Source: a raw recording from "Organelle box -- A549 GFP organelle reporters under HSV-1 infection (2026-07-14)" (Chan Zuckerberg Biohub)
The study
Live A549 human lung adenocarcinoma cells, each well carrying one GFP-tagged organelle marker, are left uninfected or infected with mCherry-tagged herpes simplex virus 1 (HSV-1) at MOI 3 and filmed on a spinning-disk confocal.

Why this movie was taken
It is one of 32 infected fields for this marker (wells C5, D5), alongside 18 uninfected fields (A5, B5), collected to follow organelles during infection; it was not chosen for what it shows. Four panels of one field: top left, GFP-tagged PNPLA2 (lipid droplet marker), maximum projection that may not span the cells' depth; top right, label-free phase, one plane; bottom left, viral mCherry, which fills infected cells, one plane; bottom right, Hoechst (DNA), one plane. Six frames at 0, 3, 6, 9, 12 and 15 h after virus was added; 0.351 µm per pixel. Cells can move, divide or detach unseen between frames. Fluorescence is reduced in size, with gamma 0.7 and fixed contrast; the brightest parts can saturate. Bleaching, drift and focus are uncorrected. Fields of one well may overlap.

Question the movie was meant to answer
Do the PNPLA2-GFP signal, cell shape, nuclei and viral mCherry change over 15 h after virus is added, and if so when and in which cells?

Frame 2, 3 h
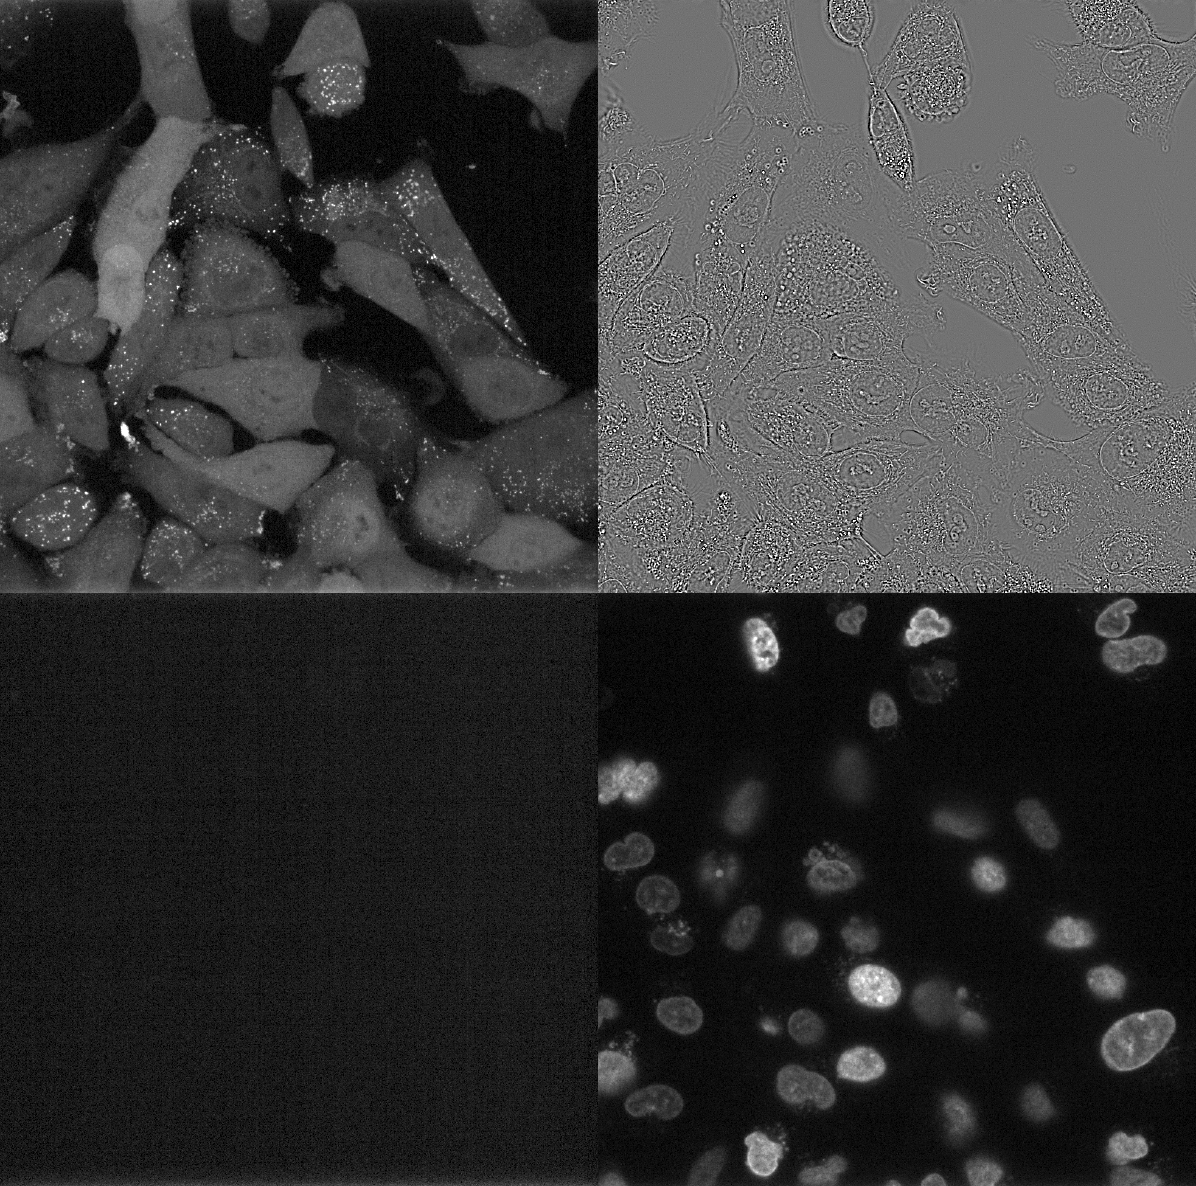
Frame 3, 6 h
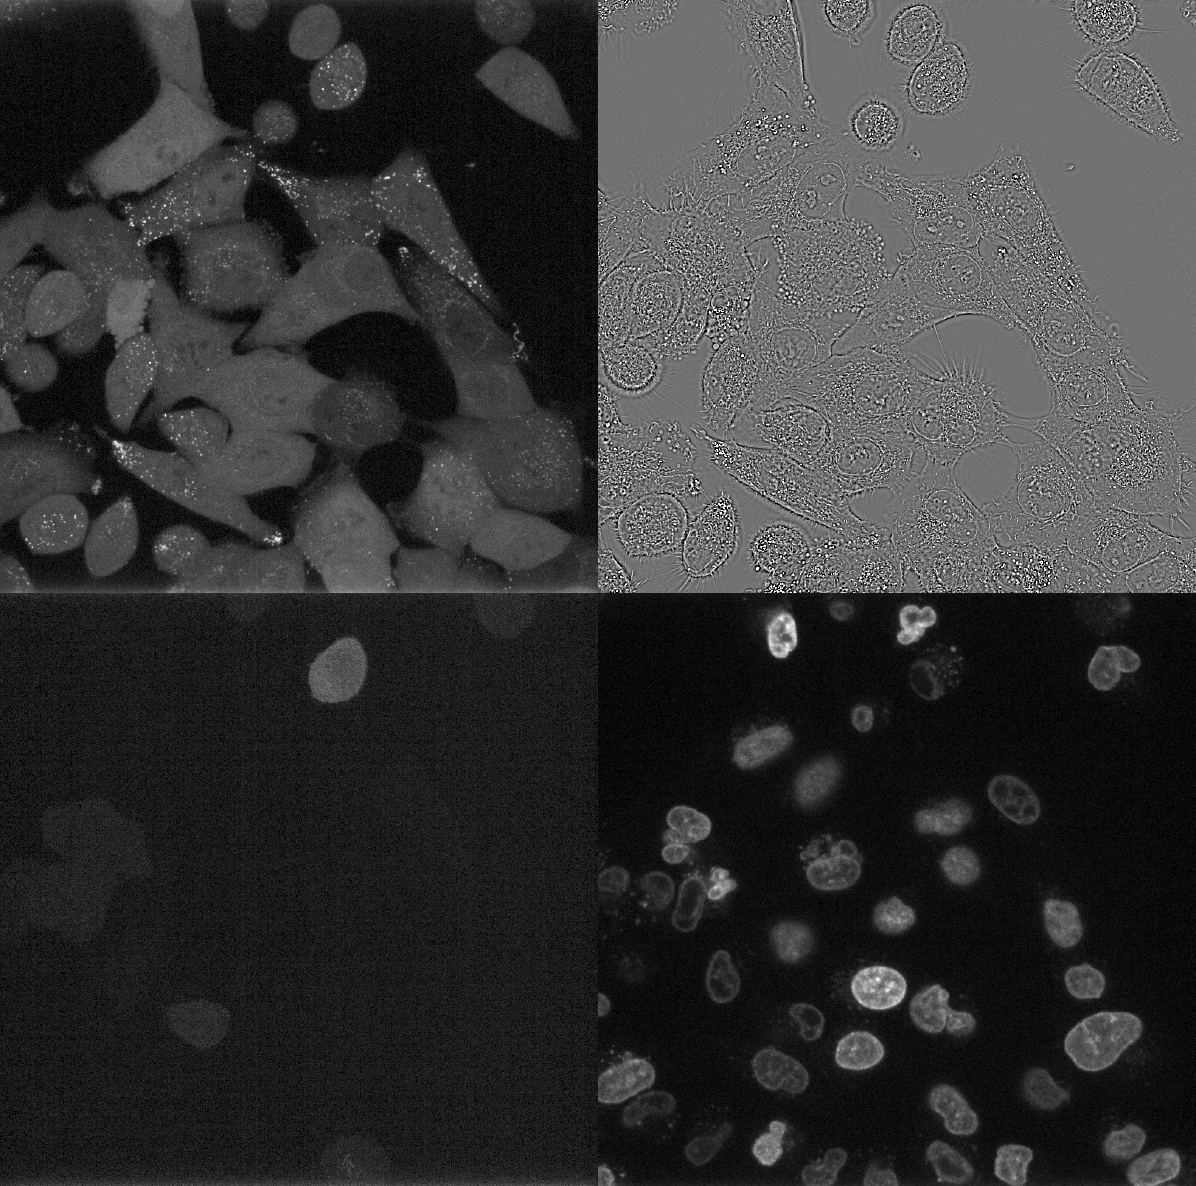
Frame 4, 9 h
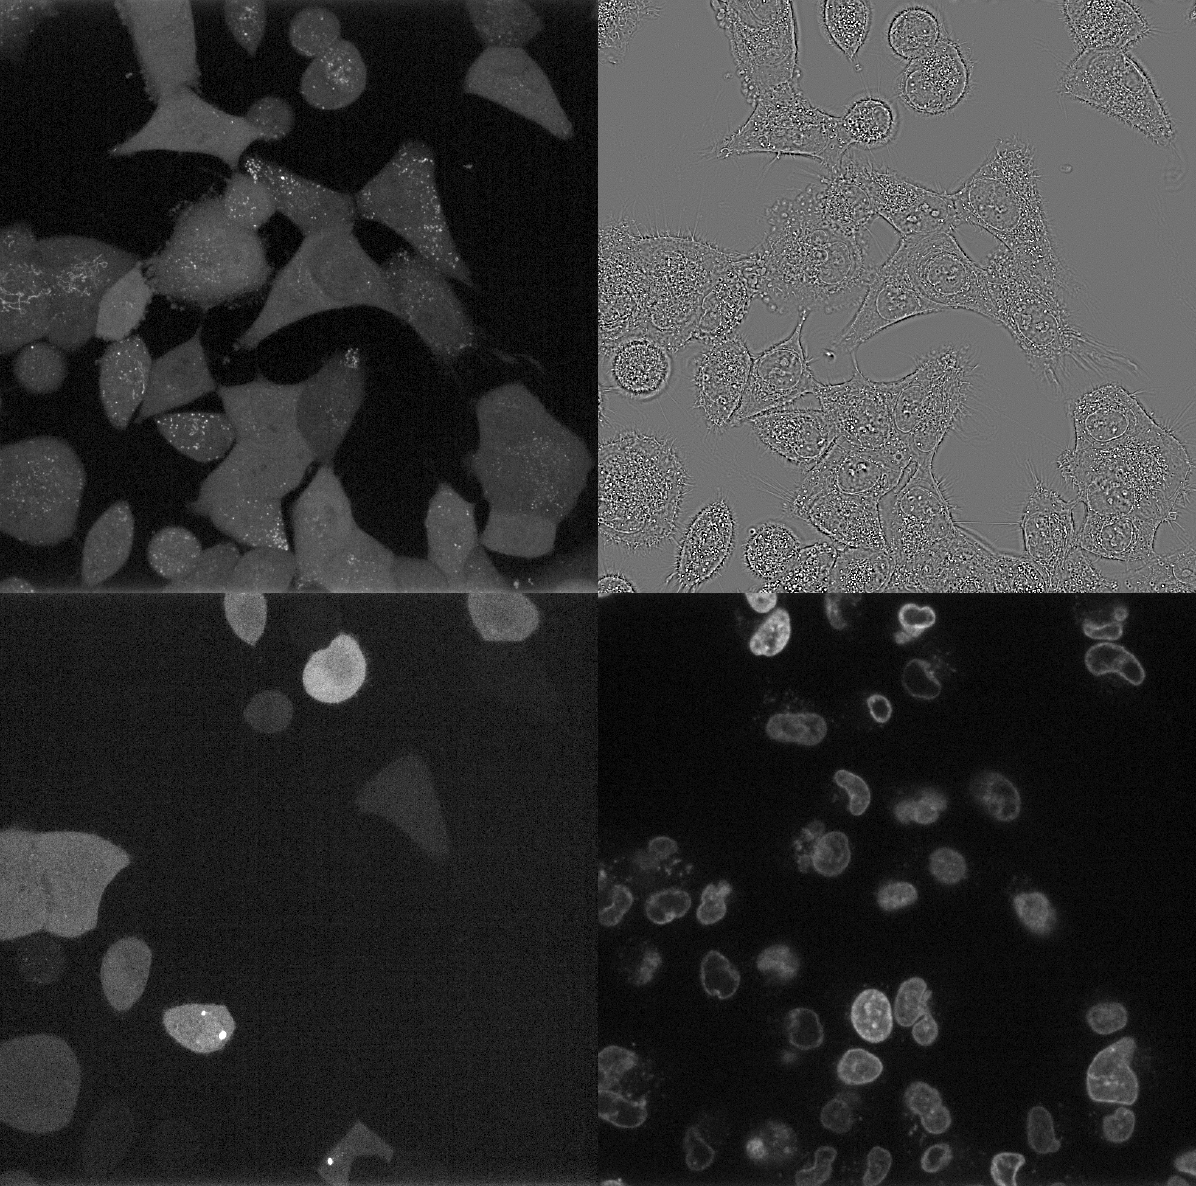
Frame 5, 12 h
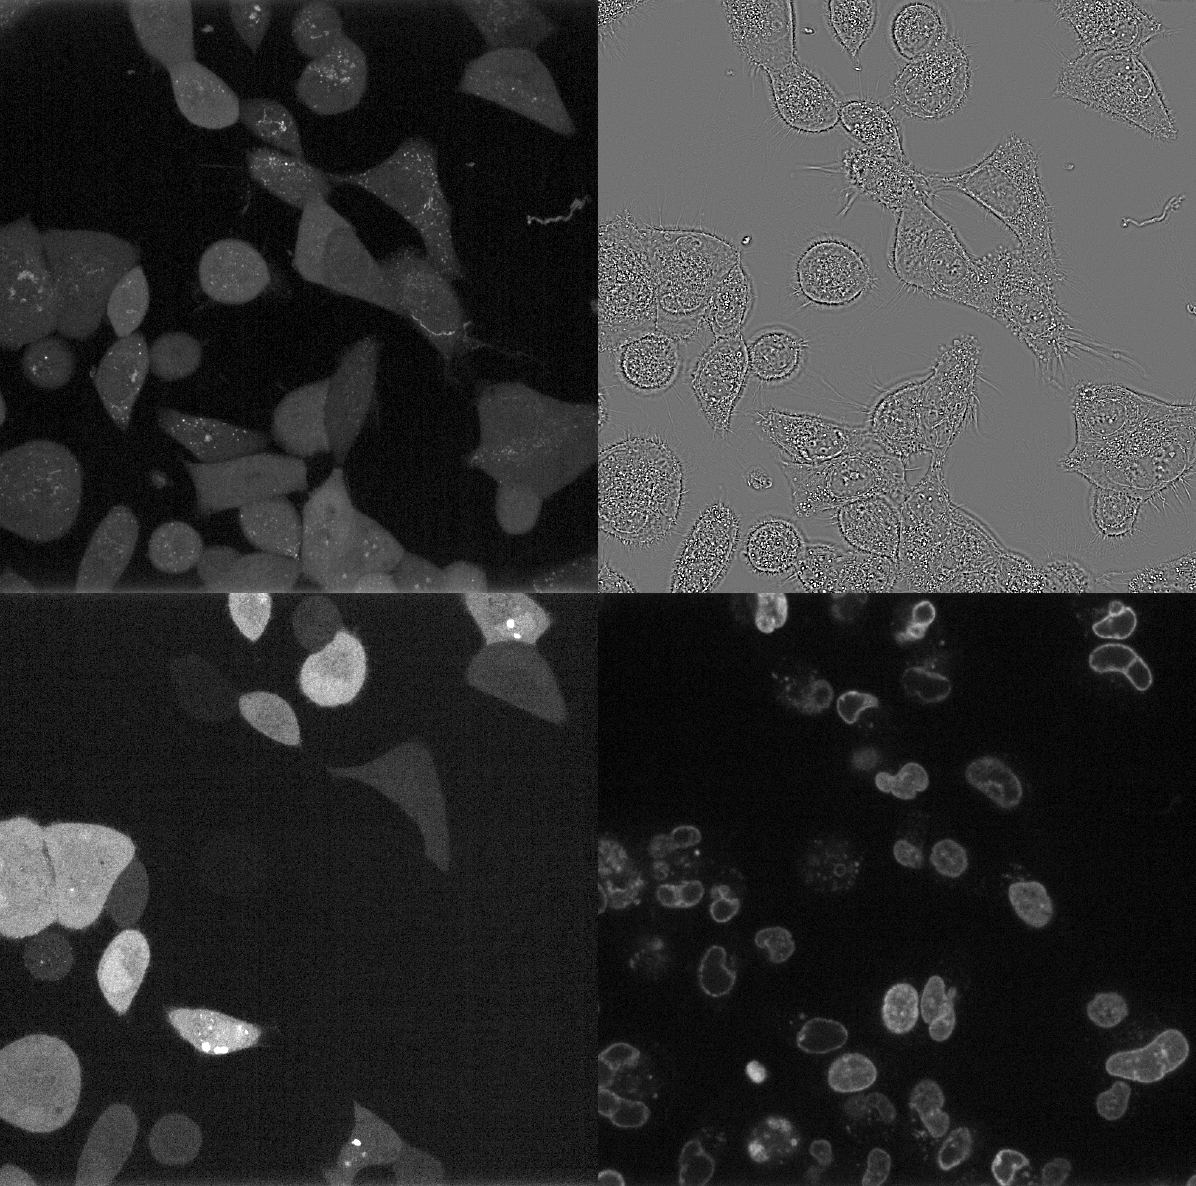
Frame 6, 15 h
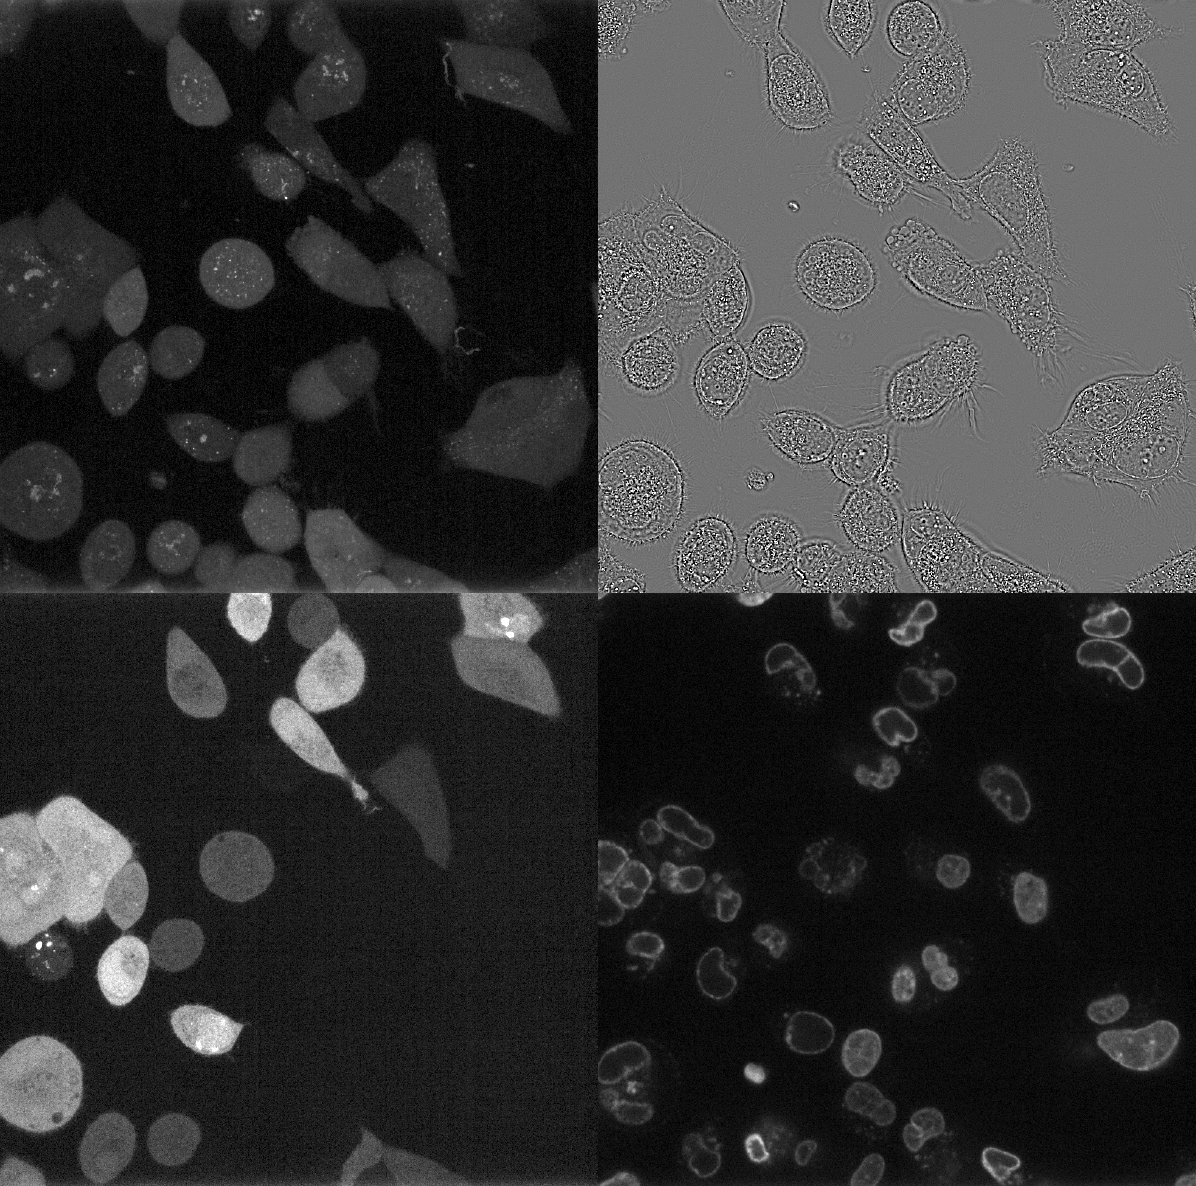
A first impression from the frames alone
PNPLA2 leaves a punctate pattern for a branching network, then collects into clumps, at different times in different infected cells. Seen: in the left-edge group PNPLA2 is mostly dots at 6 h, forms branching threads at 9 h, and is in clumps by 12-15 h. The lower-left expressor shows short threads at 12 h and branched central clumps at 15 h, as if following a similar course later. Uninfected fields show only fine perinuclear strands and short threads. Established: PNPLA2 reaches droplets from the early secretory pathway by a GBF1/COPI-dependent route, and accumulates at ER exit sites when that delivery is blocked in other cells. Inference: HSV-1 may strand the lipase on tubular ER, ERGIC or Golgi membranes, or cluster droplets along remodelled membranes. Either would alter access to stored fatty acids while the virus is making envelopes. The sequence rests on few cells and 3 h steps.

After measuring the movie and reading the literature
Fat-splitting enzyme briefly forms threads in herpes-infected wells
In 13 lung cells from four herpes-infected fields, a tagged fat-splitting enzyme that normally sits in small dots lit up a network of threads, which had gone or shrunk by the next image or the one after wherever later images could be checked; 12 of the 13 cells made viral protein, one never visibly did, and what the threads are is unknown.

Tests the claim needs, first. An organelle marker, a neutral-lipid dye and a free-GFP control are absent, so the identity of the threads and any effect on stored fat are untested. Imaging faster than 3 h is absent. The blinded comparison for threads was run twice and did not reach p=0.05 (0.06, then 0.41 against controls), and one network cell never showed mCherry.

PNPLA2 starts the breakdown of stored fat. Its GFP form marks small dots in uninfected A549 cells. In the main movie, two infected left-edge cells carry dots at 6 h, a sharp branching network at 9 h, and almost none by 12 h; one then gathers clumps, the other weak spots. An unblinded census found 13 network cells in four of four infected fields from both wells, and none in two uninfected fields followed for 18 h. Twelve of 13 were mCherry-positive at that frame, 11 of these below 120 grey levels. One cell had threads at 3 h, ahead of its mCherry.

The network is short-lived: in 7 of 8 cells followed, it was gone or much reduced at the next frame. Clear conversion to clumps was seen in 1 of 8 and partly in another. The first reader's sequence of dots, threads and clumps is therefore right for a few cells, but not general. Clumps themselves associate with mCherry-positive cells in both crop sets (14/68 v 1/60; 7/58 v 0/70), though in set 2 the infected versus uninfected comparison was not significant (7/90 v 0/38, p=0.10).

Could processing have made it? GFP is a maximum projection that may miss depth, so separate tubules may look joined, and threads moving out of the projected depth could look lost. It would not draw continuous bright threads only in infected fields, but flattened uninfected and rounded infected cells differ in depth and cannot be fully matched. Gamma and fixed contrast are the same in all movies. mCherry and Hoechst are single planes, so dim mCherry outside the plane may be missed.

The nearest opened work, PMC9262197, reports branched mitochondria in HSV-1 infection, growing late; PMC7948757 reports Golgi and microtubule remodelling. PMC3138737 links PNPLA2 delivery to GBF1 and COPI. These make mitochondrial and secretory readings both plausible. No paper comes with the record, and searches found no PNPLA2 network in herpes infection. What is new, if it holds, is a passing thread pattern of this lipase in infected wells. It should be scored blind across all 50 fields, aligned to mCherry onset, with matched rounded uninfected cells.

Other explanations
1. Mitochondria, about 20%. HSV-1 makes them elongated and branched (PMC9262197, PMC7948757), like the shape. Against: that change grows late in infection, while this network fades within about 3 h.
2. Endosomal, TGN or fragmenting Golgi membrane, about 20% (overlaps the main candidate). Late Golgi fragmentation would suit the clumps.
3. Signal lined up along bundled microtubules, about 15%. HSV-1 detaches and bundles microtubules (PMC7948757). Threads look continuous, but 0.351 µm pixels cannot exclude beads.
4. Stress, rounding or bystander signalling rather than virus in that cell, about 25%. For: the mCherry-negative network cell was rounding. Against: many rounded cells in the same fields lack networks, and some network cells are spread. No uninfected rounding control of adequate number was counted.
5. Projection, focus or overlap: about 5-10% as the whole explanation (see full report).
6. mCherry bleed-through, below 3%: mCherry is diffuse where GFP is threaded, and one network cell has no mCherry.
7. Debris or retraction fibres, below 3% for the counted cells.
8. An effect of the GFP tag or its expression level interacting with infection: not testable; no free-GFP control.

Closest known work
Nearest opened: PMC9262197 (searched passages). Same: HSV-1 infection gives branched networks of an organelle and a transient early change in lipid droplets (larger). Differs: the network is mitochondrial and increases late; no PNPLA2 in the passages read. Left as new: a short-lived thread pattern of PNPLA2-GFP in infected wells.
PMC7948757 (opened, searched passages): staged imaging of Golgi, mitochondria, microtubules; juxtanuclear gathering and late Golgi fragmentation; no lipid droplet or PNPLA2 passage found.
PMC3138737 (opened): PNPLA2 binds GBF1; blocked delivery leaves it at ER or exit sites. Same protein, no virus, no branching threads in the parts read.
PMC3669214 (opened; matches only in references): droplet-targeting motifs; no virus in abstract.
Abstracts only, not opened: PMC7316345 (ATGL in hepatitis C assembly), PMC8280141 (early droplet induction by viruses), PMC9366835 (HCMV contacts, compared with HSV-1).

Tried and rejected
Skeleton length, Hessian ridge (a check failed on a library version) and line-continuity filters were dominated by dense dots, nuclear edges and cell necks; the ridge mask also admitted background. They did catch visible networks but do not discriminate, so their weak contrasts are neither support nor refutation. Set 2 of the crop scoring had an arithmetically masked key printed beside the images, so it is less blind than set 1. My first version said that no network occurred in mCherry-negative cells; a check shows one, and that claim is withdrawn. Searches 14, 17, 18, 24, 25, 31, 32, 37 found no report of this.

